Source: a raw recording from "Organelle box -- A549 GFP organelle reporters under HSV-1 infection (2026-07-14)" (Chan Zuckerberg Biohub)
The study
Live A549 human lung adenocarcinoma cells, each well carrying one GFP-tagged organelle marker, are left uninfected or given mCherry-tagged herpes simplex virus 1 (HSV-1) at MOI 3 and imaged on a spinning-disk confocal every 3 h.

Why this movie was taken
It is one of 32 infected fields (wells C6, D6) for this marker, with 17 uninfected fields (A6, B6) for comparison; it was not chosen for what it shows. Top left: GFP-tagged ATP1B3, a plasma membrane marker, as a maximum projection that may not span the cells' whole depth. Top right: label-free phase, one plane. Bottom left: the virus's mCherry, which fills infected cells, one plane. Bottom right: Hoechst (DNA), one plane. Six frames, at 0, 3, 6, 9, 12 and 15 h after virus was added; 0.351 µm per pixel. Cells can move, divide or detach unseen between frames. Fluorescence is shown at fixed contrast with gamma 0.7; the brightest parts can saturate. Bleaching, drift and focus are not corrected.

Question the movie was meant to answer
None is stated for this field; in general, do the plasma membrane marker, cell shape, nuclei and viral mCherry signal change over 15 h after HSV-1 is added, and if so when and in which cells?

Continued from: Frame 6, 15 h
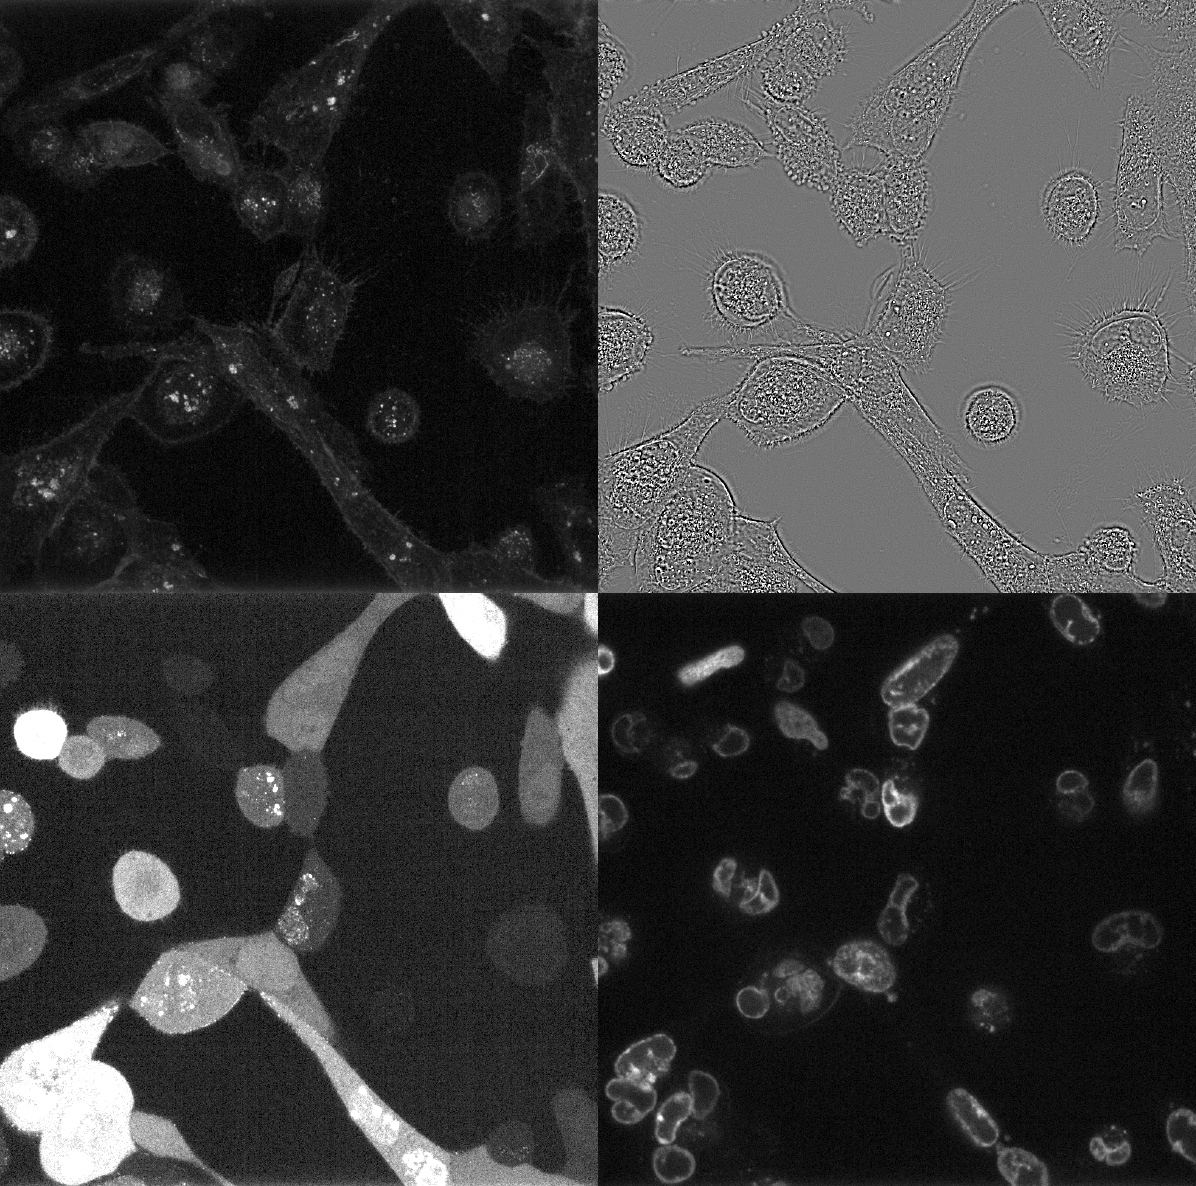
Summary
HSV-1 takes over A549 cells through staged gene expression, and this field shows cells entering that programme out of step. At 0 and 3 h the cells migrate in a loose sheet with no mCherry above background. At 6 h about four cells are clearly positive, and several nuclei are hollow. In other work, growing viral replication compartments displace chromatin in this way (PMC6832731).

By 9 h the early cells express strongly, some with nuclear mCherry patches, and the sheet has broken into rounded cells, strands and spindles edged by retraction fibres. By 15 h nearly all cells carry mCherry, through late starts, secondary infection or both. Rounding is not universal: a spindle, binucleate from 9 h, stays stretched as it expresses.

ATP1B3 within cells falls by about two-thirds, against 17–37% in uninfected wells, while puncta become fewer and coarser. Bleaching is therefore not the main cause. In other work, HSV-1 shuts off host proteins and strips some from the surface (PMC7539533); neither is measured here. Lobed nuclei were present at 0 h, so lobing alone is not a viral effect.

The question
Yes, all four readouts change, and three uninfected fields show that most of the change goes with infection. Viral mCherry appears between 3 and 6 h in a minority, brightens at 9–12 h and reaches 35 of 38 nuclei or nuclear lobes by 15 h. Nuclei hollow out from 6 h, some before visible mCherry; at 15 h chromatin-rimmed nuclei make up about three-quarters across three infected fields and a tenth in controls. Cell cover falls from about 84% at 3 h to 75% at 6 h and about half at 15 h, in positive and negative cells alike, while the controls are confluent by 9 h. ATP1B3 dims at 3 h in this well but much less in a second infected well, then clearly in both from 6 h. Which negative cells are already infected stays open, because the reporter may lag and 3 h gaps limit tracking.

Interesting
1. Two nuclei in one mCherry-filled spindle are out of step. At 9 h one is speckled and the other is not; at 12 h the first has large patches and the second fine speckles; by 15 h both have large patches. They seem to run the same sequence about 3 h apart, perhaps from separate viral genomes. Only one nucleus was seen there at 6 h, so a cell may have fused or joined. Moderately sure of the asynchrony, less sure it is one cell. Test: faster imaging with a membrane dye and labelled viral DNA.

2. Retraction and hollow nuclei can precede visible mCherry, as in the right-edge cell and the cell below the upper strand, both hollow at 12 h and positive at 15 h. The reporter may lag behind replication. Fairly sure of the order in these cells. Test: stain ICP4 and ICP8, with and without a viral polymerase inhibitor.

3. Several early-expressing cells have multiple or lobed nuclei. Larger or polyploid cells may capture more virus, or fusion may contribute. Low confidence, since the early small round cell was small and rounded by 3 h. Test: relate nuclear number and cell area at 0 h to mCherry onset across all infected fields.

